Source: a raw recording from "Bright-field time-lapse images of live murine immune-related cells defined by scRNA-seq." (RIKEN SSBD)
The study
The depositors filmed single live mouse cells, then isolated each with an automated cell picker and assigned its type by single-cell RNA sequencing. One set covers three cell lines (T cell, leukemia, hematopoietic progenitor); the other covers primary blood CD4+ T, CD8+ T and B cells. No treatment or control is recorded.

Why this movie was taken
It is one of many recordings pairing a cell's appearance over time with its sequenced type. This cell was typed as the hematopoietic progenitor line; the three lines were apparently imaged as a mixture (inferred from the file name). Greyscale bright field, Nikon Ti2-E, 20x objective, one focal plane; brightness is optical contrast and depends on focus, not a reporter. 30 frames, 1 min apart, 0 to 29 min. The field is 32 x 32 µm, enlarged 4x to 0.08 µm per pixel, with fixed contrast and no frames dropped or averaged. The crop appears re-centred on the cell in each frame (inferred), so travel across the dish cannot be read. Any other cell in view is of unknown type, and no label marks the picked cell. Medium, temperature and substrate are unknown.

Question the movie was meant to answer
No specific question is stated; what do the shape, outline, internal texture and any contacts of the cell look like over 29 min, and do they change?

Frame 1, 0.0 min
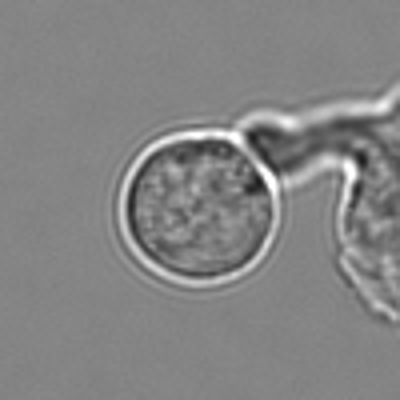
The system is a small group of blood-lineage cells from a mixed culture of mouse T-cell, leukemia and hematopoietic progenitor lines. The near-central round cell is probably the one later sequenced as a progenitor, though nothing marks it; its neighbour's type is unknown. In such cells generally, a contractile actin-myosin cortex under the membrane keeps a weakly attached cell round, while local actin polymerisation or weakened cortical attachment can push out protrusions. The recording asks how stable shape, interior and contacts are over half an hour, without any recorded stimulus.

At the start, the round cell is about 12 µm across with a smooth, unbroken edge and no protrusions, as expected if cortical tension is even and adhesion weak. Its cytoplasm is finely granular, with a dark inclusion just inside the contact, perhaps a vesicle or granule cluster; no nuclear boundary can be resolved. The neighbour is strongly polarised: its irregular body sends out a thick arm, roughly 8 µm long, whose blunt end meets the round cell. The round cell's margin is flattened there, so the two surfaces appear pressed together or adherent. The arm could be an advancing protrusion or a trailing tail still attached; one frame cannot show which, nor whether the contact carries any signal.

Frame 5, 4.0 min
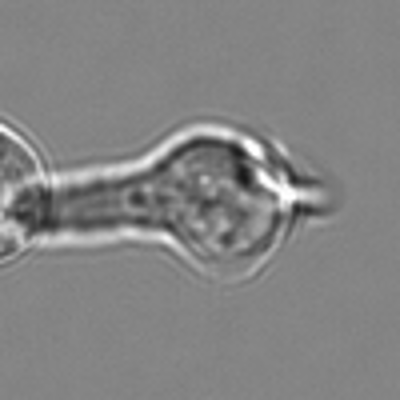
The polarised neighbour is remodelling its whole body while staying in contact with the round cell. The crop switches to this neighbour at 2 min, so the first note's guess that the round cell was the one sequenced is now doubtful; this is not a round cell becoming elongated.

By 1 min the arm's blunt end lies within the round cell's outline and remains there. That cell's edge continues across the arm, suggesting overlap at different heights, though indentation is possible. At 1 min a thin, nearly granule-free sheet about 8 µm wide fans out from the flank beside the arm, probably an actin-driven lamella; it is gone by 2 min. Protrusion then appears at the far end, with irregular folds at 3 min and a narrow projection by 4 min, so the cell is not committed to one front.

The neighbour spans about 25 µm at 2 and 3 min. By 4 min its granular contents have gathered into a rounder body, exposing roughly 9 µm of arm; cortical myosin contraction could drive this flow. The arm may be a trailing tail, but with fronts beside it as well as opposite, and no readable travel, that is unproven. The visible part of the round cell stays smooth.

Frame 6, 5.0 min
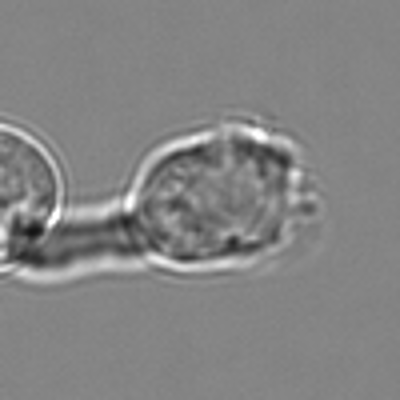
The polarised cell is consolidating: its contents are packing into a broader oval body while the arm to the round cell becomes emptier. The body grows from roughly 11 to 12–13 µm long, and a tapered join has become a sharp neck, with the granule seen in the arm at 4 min no longer there. Cortical myosin contraction around the neck could squeeze cytoplasm bodyward, although partial rounding under general cortical tension would look similar.

The arm itself has hardly shortened. The part exposed between the two bodies falls from about 9 to 6 µm, but the arm can be followed under the round cell to its end, and its whole length stays near 10–11 µm. The round cell has mostly shifted further over the arm, so the narrower gap says little about contraction there, and it neither supports nor weakens the trailing-tail reading.

At the far end, the narrow projection has given way to small knobs, probably short-lived blebs or ruffles, so that front has not extended. The round cell's free edge stays smooth.

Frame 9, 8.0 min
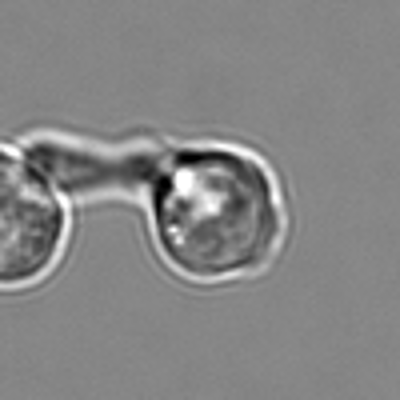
The polarised cell has lost its active front and rounded up, yet it keeps the arm to its neighbour. At 6 min the far end carries a stubby spike and a ragged fringe. By 7 min a folded protrusion with a thin surrounding sheet juts from a different side, so protrusive activity has shifted, probably through fast actin turnover. By 8 min the protrusion is gone, leaving a nearly round body about 11 µm across with a low bulge, as expected if cortical contraction overtook actin assembly. Refractile patches near the neck may be vesicles, or lensing by a now thicker body.

The arm keeps its length, about 10–11 µm from end to neck, and only its overlap with the round cell varies; by 8 min it has a slight waist. Between 5 and 6 min the round cell swings from one side of the arm to the other while still overlapping it, suggesting a flexible tether and a loosely held cell. A steady arm on a body that has lost its front fits a uropod-like tail, but does not prove it.

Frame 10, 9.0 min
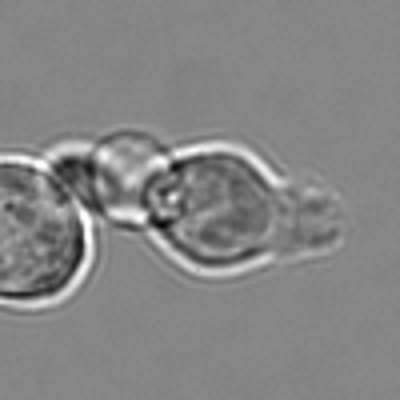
The polarised cell has re-established a front opposite its arm, ending the rounded pause within a minute. Its body has tapered toward a thin, ruffled protrusion about 5 µm long, whose low contrast and streaks suggest a flat, actin-rich lamella. The large bright patches inside have faded as the body changed shape, which favours lensing by a thick, rounded cell over vesicles for most of them. A compact granule cluster remains at the neck, so organelles may be held at the rear, as in the uropods of other migrating leukocytes.

The arm has swollen into a bulge roughly 6 µm long and wider than the arm was. Its reversed edge contrast suggests that it sits at a different height. Cytoplasm squeezed rearward by cortical contraction, or a large bleb, could explain it, though a small body drifting over the arm is possible. The arm's end still overlaps the smooth round cell. A front and rear on one axis strengthen the tail reading.

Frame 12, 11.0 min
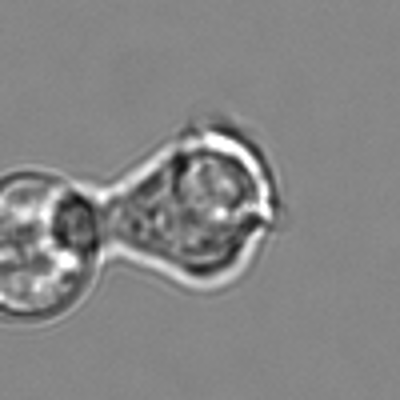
The polarised cell is again losing its front, while its rear has drawn up close to the round cell. At 10 min the smooth lamella has become a broad, ragged edge, and the body measures about 15 µm. By 11 min this edge has retracted into a blunt end with a thick rim of altered contrast, probably a folded or lifted ruffle, beside a small cleft. Actin-driven spreading and cortical contraction thus seem to alternate within minutes.

The arm's bulge is gone by 10 min. The arm is then only about 5 µm long, half its 8-minute length, and the granular body begins about 4 µm nearer the round cell, so the bulge was probably cytoplasm filling the arm's base and merging with the body; a retracted bleb or a drifting body remains possible. Granules still sit in the rear, supporting their retention there.

By 11 min the body tapers almost directly into the contact. The round cell's edge contrast has reversed, so it has probably changed height and slid further over the arm's end. Its smooth outline suggests passive movement, and the overlap persists.

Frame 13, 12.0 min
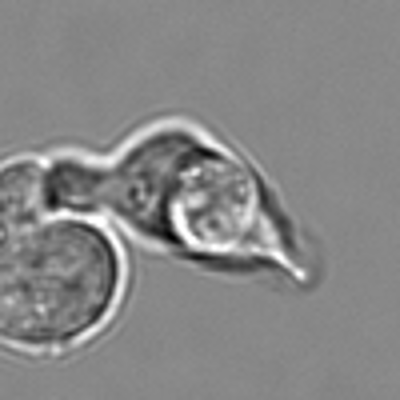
The polarised cell has pushed out a new front within a minute of retracting the last one. Its blunt end now tapers into a pointed protrusion about 5 µm long with a thin fringe, probably driven by fast actin assembly, though a lifted, folded lamella would look similar.

Behind the front, the rounded region hinted at under the rim at 11 min is now a sharply bounded body about 7 µm across. Its bright interior and reversed rim match those of the arm's bulge at 9 min, so it is more likely a thick, raised part of the cell; it may hold the nucleus, but its outline cannot be taken as the nuclear edge. The granules remain between it and the arm. In migrating T cells the microtubule-organising centre sits behind the nucleus, toward the uropod (PMC2808253), so a rear granule cluster is compatible with the arm being a uropod.

About 5 µm of arm is exposed again as the round cell has swung to one side, so the near-loss of the arm at 11 min was mostly overlap. The contact persists, but a granular lobe now lies beyond the arm's end: either part of an indented, deformed round cell or a third cell, cut off by the crop.

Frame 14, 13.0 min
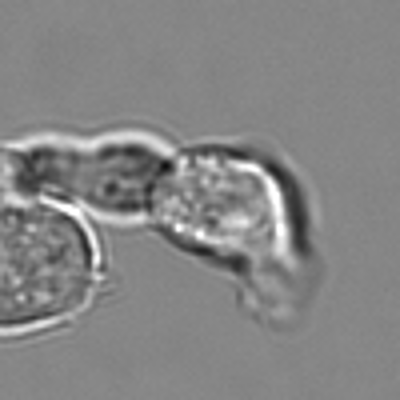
The polarised cell is stretching and dividing its contents into two compartments while its front spreads. The pointed tip has become a thin, folded ruffle about 6 µm long, bent to one side, with a faint fringe along the adjacent edge. This suggests actin-driven spreading of the front that was just forming.

Behind it, a granular front body about 10 µm long meets a smoother rear segment at a narrowing about 6 µm wide. A contractile actin-myosin ring could make this waist, but reversed edge contrast shows that the two parts lie at different heights, so a tilted or bent cell could look similar. The 7 µm round outline has not persisted, and its bright rim now lies on the front side, which weakens the earlier nucleus reading.

The rear segment, now about 10 µm long with the arm, still contains a dark granule and still meets the round cell, consistent with an anchored uropod under tension. The round cell now bears a small frayed spot on its free edge, either fine projections or attached debris.

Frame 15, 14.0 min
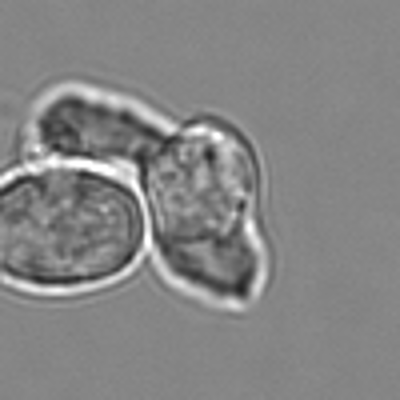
The polarised cell has bent around its neighbour, changing a contact near its rear into a long side-by-side one. The rear segment, still about 10 µm long, now lies along the round cell, and the granular middle presses against its end. A single sharp boundary separates them, with little overlap visible. Adhesion spreading along the membranes could draw them together, though rotation of two loosely held cells would look similar.

The rear's blunt end is now exposed and apparently free, with only small knobs at its base. This weakens the earlier view of a uropod anchored at its tip and under tension.

The ruffled front has become a smooth, blunt lobe about 5 µm long, probably as actin-driven ruffling gave way to contraction or cytoplasm filled the protrusion. The waist persists, and a second boundary sets off this lobe. The rounded middle, about 9–10 µm across, probably sits higher or is thicker; it may hold the nucleus, but that is unproven. The round cell appears oval and flattened along the contact, so it deforms under pressure or adhesion.

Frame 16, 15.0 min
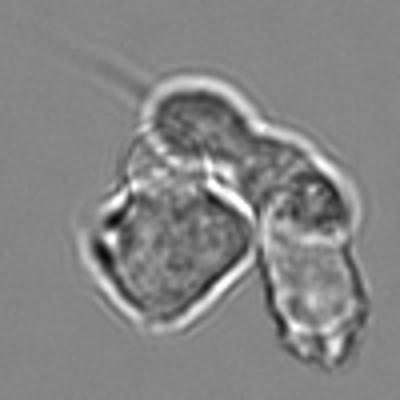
The polarised cell has rebuilt a front while still curled around its neighbour, and the neighbour has, for the first time, lost its smooth outline. The blunt front lobe has given way to a segment about 10 µm long and 7–8 µm wide, tipped by a ragged fringe, consistent with renewed actin-driven ruffling. Its reversed edge contrast, previously in the middle of the body, suggests that the raised or thicker part has shifted forward, perhaps as cytoplasm or the nucleus moved in. Dark granules lie just behind this smoother segment. The rear has rounded into a blunt lobe, so it looks less like a stretched tail. A faint line about 10 µm long leads away from it, possibly a tether or retraction fibre, or only a fibre lying out of focus.

The neighbour is now angular, with straight sides and a granular extension reaching under or against the rear lobe. Adhesion pulling on its cortex, or its own protrusion, could explain this; passive squeezing alone seems less likely.

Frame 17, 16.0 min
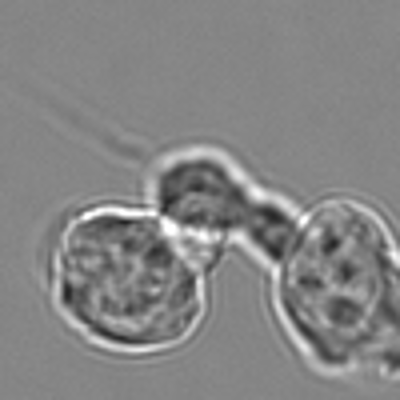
The polarised cell has uncurled from its neighbour and stretched, so the long side-by-side contact of the past two minutes has opened. A gap of about 6 µm now separates its main body from the round cell, and a bridge about 4 µm wide joins that body to the rear lobe. Forward traction with the rear held back could draw out such a neck, although cortical contraction there would look similar.

Ahead of the bridge, a sharply outlined oval about 8 by 10 µm contains several dark spots 1–2 µm across. It may be a large nucleus, with nucleoli or chromocentres. However, its upper margin coincides with the cell's own edge, so it could equally be a raised, granule-filled part of the body. The front lies beyond the crop.

The neighbour has regained a nearly round, smooth outline, so its angular shape was reversible, as expected if a tense cortex recoils after adhesion or pressure eases. A small granular wedge still links it to the rear lobe. The faint line still meets that lobe and runs at least 13 µm to the crop's edge, favouring an attached tether over a stray fibre.

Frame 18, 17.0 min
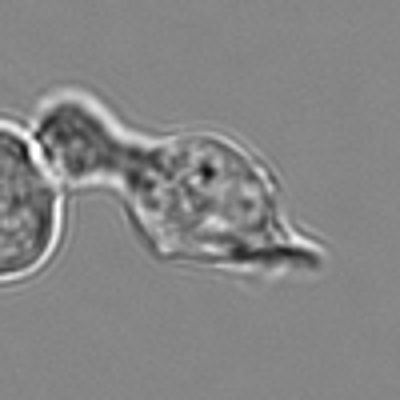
The polarised cell is spreading its main body away from the neighbour while its rear stays pressed to it. The body, about 12 µm long and 9–10 µm wide, is bounded by thin lines and a straight side meeting at a sharp corner, as expected if it has flattened and is stretched between adhesions. The rear lobe keeps a thick, out-of-focus rim, so it probably rides higher and grips the dish less. The front, now in view, carries a dark ridge about 7 µm long with a faint fringe, probably an actin-rich ruffle or folded lamella; it may have existed at 16 min outside the crop.

The lobe and bridge have shortened from about 11 to 8 µm, consistent with rear contraction or cytoplasm moving forward, and dark granules sit where they join the body. The sharp oval has blurred among scattered dark spots, as expected if its outline depended on the body's height, so the nuclear reading remains unproven.

The granular wedge is gone, leaving one direct boundary about 4–5 µm long with the smooth neighbour. The faint line is not visible, but only about 3 µm beyond the lobe lies within the crop, so its loss here says little about the tether.

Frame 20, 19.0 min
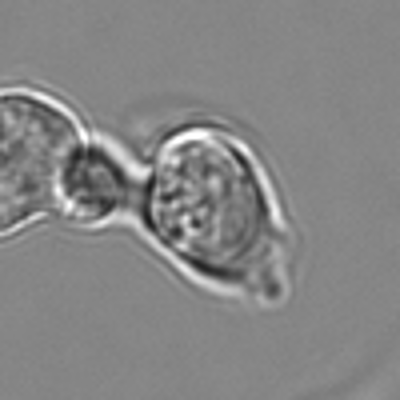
The polarised cell keeps relocating its front, while its rear stays joined to the neighbour. The dark ridge is gone by 18 min, and a ragged, folded fringe appears on a different side of the body, with a smooth, thick-rimmed bulge opposite. By 19 min that front is lost too. The main body is a compact oval about 9 by 11 µm with a small knobbed tip, and a faint sheet lingers on the side ruffled at 18 min. Unstable actin assembly alternating with cortical contraction would explain this, though the body may also have rolled on its neck.

Granules now crowd the half facing the neck, and a smoother, finely outlined oval lies ahead of them. This supports the nucleus-ahead-of-organelles order, but still does not prove it.

The rear lobe has become a knob about 5 µm across, and its neck shortens from roughly 3.5 to 2 µm, consistent with contraction. Its flat contact at 18 min becomes rounded and set within the neighbour's outline by 19 min, through indentation or overlap.

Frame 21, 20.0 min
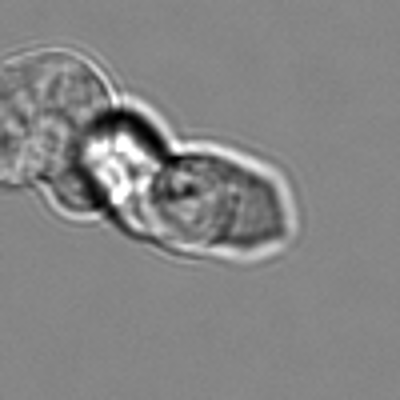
The polarised cell has raised its rear over the narrow neck and built a broader front. The neck seen at 19 min is hidden or gone: a refractile rear segment about 7 µm across, with intense bright patches and a thick dark rim, now abuts the neighbour. Such contrast suggests lensing by a raised or thickened rear, so the patches need not be new vesicles. Cytoplasm squeezed rearward, as the main body narrowed from about 9 to 8 µm, could have refilled the neck, but a body tilted over it would look similar.

A small lobe still shows beside the rear segment, roughly where the 5 µm knob sat, so the rear tip probably survives, partly covered; a bulge of the neighbour is possible. The contact persists through this tip or the segment over it.

At the opposite end, the small knobbed tip has given way to a smooth, angular front about 5 µm long, with few granules. Actin-driven spreading that excludes organelles would explain this, as would a cytoplasm-filled bleb. A rounded middle with a dark granule may include the nucleus, but its boundary is unclear.

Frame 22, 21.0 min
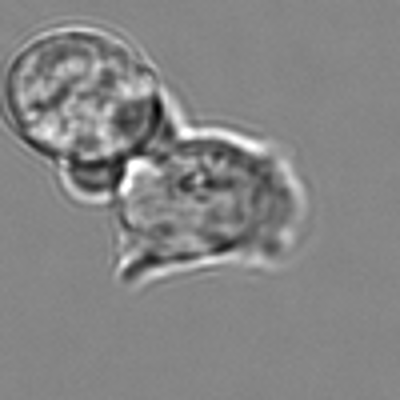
The polarised cell has flattened and spread after its rear rode high, and it now reaches out on two sides. Its main body has widened from about 8 to 10 µm, and most of the intense patches at the rear are gone within a minute, which supports lensing by a raised rear rather than new vesicles. The angular front has become a broad, uneven edge with a faint fringe, probably renewed actin-driven ruffling. A new pointed corner, about 3 µm long with a thin sheet beside it, juts back from the side away from the neighbour; it may be a lateral protrusion or a stretched adhesion left as the body shifted.

Dark granules now sit mid-body, with a smoother region behind them, so the nucleus-ahead-of-organelles order is not supported here.

The neighbour, smooth and about 12 µm across, shows an unbroken outline between the small lobe and a wedge on its other side. Both could belong to one rear lobe passing above or beneath it, favouring overlap over indentation.

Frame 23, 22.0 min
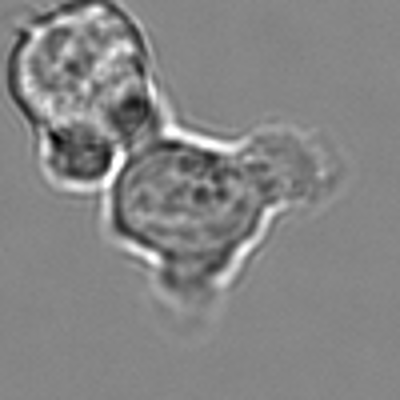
The polarised cell is now pushing out two thin sheets at once, so it has competing fronts rather than one settled axis. The uneven front has become a granule-poor lamella about 7 µm long, with a few granules at its base. A fainter sheet, about 5 µm long, extends from the flank facing away from the neighbour. Both are probably driven by actin assembly. The concave edge between them suggests a tense cortex drawn between two adhesions. The pointed corner has gone, retracted or absorbed into the second sheet.

The main body is a compact oval, about 9 by 11 µm, with dark granules gathered toward the larger sheet, further weakening the nucleus-ahead-of-organelles order.

The small lobe now shows about 5 µm of granular content and stands clear of the polarised cell's body. It was already about that wide at 21 min and matches the rear knob's size at 19 min, so it has probably been uncovered rather than grown. This favours a hooked rear tip, although with no sharp boundary toward the neighbour it could be that cell's own bulge. The neighbour is angular again, while a narrow wedge keeps the cells joined.

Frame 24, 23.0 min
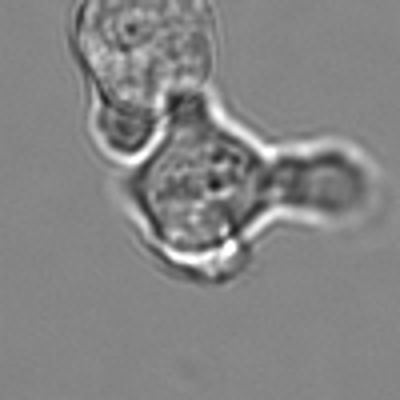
The polarised cell has partly resolved its two competing fronts: the flank sheet has collapsed while the larger protrusion persists in a different form. That lamella has become a smooth finger with a rounded tip, about 8 µm long and 4–5 µm wide. Its thick, blurred rim suggests that it has filled with cytoplasm or lifted off the dish. Contraction of the body cortex could drive this filling, although curling of the lamella would look similar. The dark granules stay clustered just behind its base, so organelles have not followed.

The second sheet is now a bright folded rim with a knob about 2 µm across, consistent with retraction and ruffling. A small corner with a faint fringe projects near the neighbour's lobe, so side activity continues.

The narrow wedge has become a dark neck about 3–4 µm wide joining the 10 µm body to the neighbour, probably a drawn-out rear under tension. The separate lobe remains with the neighbour, but part of that cell's outline crosses its base, so its ownership is still unresolved.

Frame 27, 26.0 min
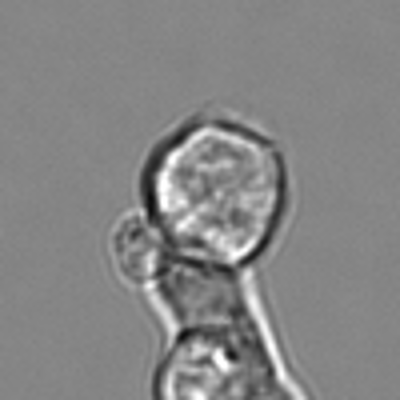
The polarised cell has abandoned its side-facing finger and realigned into one axis leading away from the neighbour. By 24 min the finger is gone and the body is about 18 µm long, tipped by a dark ridge and ragged fringe. This suggests that actin assembly shifted to a new front. The thin neck has filled into a broad rear, probably as cytoplasm flowed back. By 26 min a granular segment about 5 µm long and 6 µm wide separates the neighbour from a sharply rimmed body. Stretch or contraction could form this waist, though height differences may exaggerate it. The front is out of view from 25 min because the crop now centres on the round cell, which makes the picked cell ambiguous again.

The round cell goes from a smooth oval to slightly angular, with reversed edge contrast, probably after a height change. Its unbroken edge at 25 min runs between it and the lobe, weakening my neighbour's-bulge reading; the lobe meets the polarised cell's rear and may be its hooked tail, or a separate body.

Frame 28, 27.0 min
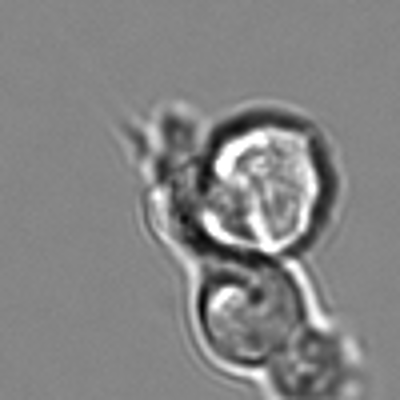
The polarised cell's rear now shows as a ragged band lying along the round neighbour and probably partly beneath it. Where the small rounded lobe sat at 26 min, a dark granular band about 10 µm long runs along the round cell's flank to a frayed end with a spike 2–3 µm long. The band's edge runs unbroken into the polarised cell's flank, so the lobe was probably its hooked tail. From the spike a faint line continues for about 5 µm, much like the one that led from the rear lobe at 15–16 min. This favours retraction fibres holding a stretched rear, although new actin-driven protrusion would look similar.

The granular waist is gone: the sharply rimmed body, about 8 µm across, now nearly touches the round cell, and a narrower granular segment lies on its far side. Contents, perhaps including the nucleus, may have shifted toward the contact; rear contraction could also close the gap.

Inside the round cell's outline, a bright line marks off a granular area continuous with the band, suggesting overlap or deep indentation. Its thick new rim fits a cell that has risen or rounded up.

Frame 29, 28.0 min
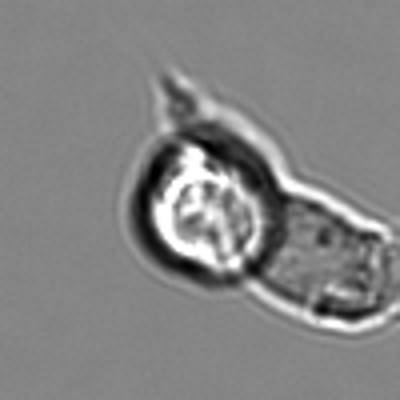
The round neighbour has swung across to the opposite side of the polarised cell's axis and now lies over its rear, so little of that rear can be read. Only a pointed cone about 4 µm long emerges beyond the neighbour. Its outer edge runs straight along that cell's flank into the polarised body, while the opposite edge reappears only on the body's side. The hidden part could therefore be a narrow tail or a broad sheet. A faint line again leads from the tip, consistent with a retraction fibre still fixing the rear.

The neighbour is probably held loosely: its thick dark rim and bright interior suggest that it has risen further out of focus, with its diameter little changed. Its internal bright patches are therefore probably lensing and overlap, not new organelles.

The polarised body's sharp 8 µm outline has opened into a broad, finely granular segment with a folded far side, consistent with flattening and forward stretch. Its front remains out of view, so forward pull is a guess.

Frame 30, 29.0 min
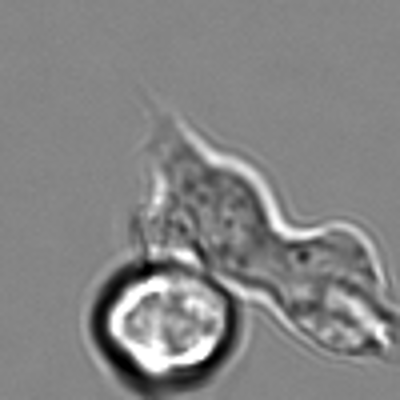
The polarised cell's rear is a broad, flattened end, uncovered as the round neighbour swings off it to one flank within a minute. The granular lobe is about 9 µm across and tapers to a point with faint fibres about 3 µm long. Because a faint line has led from this end since 27 min, the fibres are more likely retraction fibres holding a stretched rear than filopodia of a new front, though the end's role is still open.

A waist about 5 µm wide joins this lobe to a forward segment with bright folds, consistent with cytoplasm split between two spread ends and contraction between them. A frayed flap and a short edge still touch the neighbour.

The neighbour remains round and out of focus; the streak inside it has faded with the overlap, supporting the overlap explanation. Over 29 min the polarised cell kept remodelling, while its neighbour mostly stayed round and contact persisted. The crop has now left the round cell again and lies over the polarised cell's lobe, so its position still cannot show which cell was sequenced.

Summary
Two blood-lineage cells stay joined for 29 min but behave very differently. The polarised cell rebuilds its shape almost every minute, probably as actin-driven spreading alternates with cortical actin-myosin contraction. It shows a broad side sheet at 1 min, loses its front and rounds up by 8 min, sends out a new one at 9 min, retracts it by 11 min and protrudes again at 12–13 min. Its arm stays about 10–11 µm long from 4 to 8 min, then halves by 10 min. It curls along its neighbour at 14–15 min and stretches to a 4 µm bridge at 16 min. Its rear necks at 19 min, and the neck is then covered or refilled. Two thin sheets compete at 22 min; by 24 min one axis has won. By 29 min its former rear is a broad, flattened end with fine fibres.

The round neighbour lacks such protrusions, as expected of a weakly attached cell under even cortical tension. It turns angular at 15 and 22 min but recovers, swings around and over the rear, and probably sits higher at the end. Persistent contact suggests adhesion or a flexible tether; signalling through it cannot be read.

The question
Partly answered. The polarised cell's shape and outline change continually: a blunt, tapered body at 11 min, a necked one at 16 min, two sheets at 22 min and two spread segments at 29 min. The neighbour is smooth and round at 0 min, angular at 22 min and round again at 29 min. Contact persists in every frame, although its form changes. Internal texture is less certain: the polarised cell's granules do move, but many bright patches follow height and focus. The movie cannot securely assign either behaviour to the progenitor line, because neither cell is marked and the crop moves between them at 2, 25 and 29 min. Three other recordings of the progenitor line each show a single near-round cell, with length never above about 1.2 times width, like the neighbour here. One leukemia cell and one T cell reach about 1.5. That leans toward the round cell being the progenitor, but so few lone cells cannot decide it.

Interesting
1. The polarised cell shifts its front within minutes, and two sheets compete at 22 min before one axis remains. This could mean unstable polarity without a steady cue; in T cells, excess Rac activity gives multiple lamellipodia and no stable uropod (PMC2928276). I am confident of the shape changes, unsure of the cause. Actin and Rac reporters, with and without a chemokine gradient, would test it.

2. The rear contact survives repeated necking, swinging and stretching, and a faint fibre leads from the rear at 15–16 and 27–29 min. It may be uropod-mediated adhesion with retraction fibres, or incomplete separation after division. Uropods rich in CD44 also form in cultured human CD34+ progenitors (PMC2794375), so a uropod would not identify the cell type. Persistence is clear; mechanism is not. Label membranes and CD44, block integrins, look for a midbody, and track from before contact.

3. A sharp oval with dark spots lies ahead of the bridge at 16 min, while granules' position relative to the body changes later. It may be the nucleus, but its margin merges with the cell's edge, and similar outlines elsewhere follow height. Confidence is low for both the nucleus and its movement. Live DNA and lysosome dyes in z-stacks, with and without myosin inhibition, would test both.

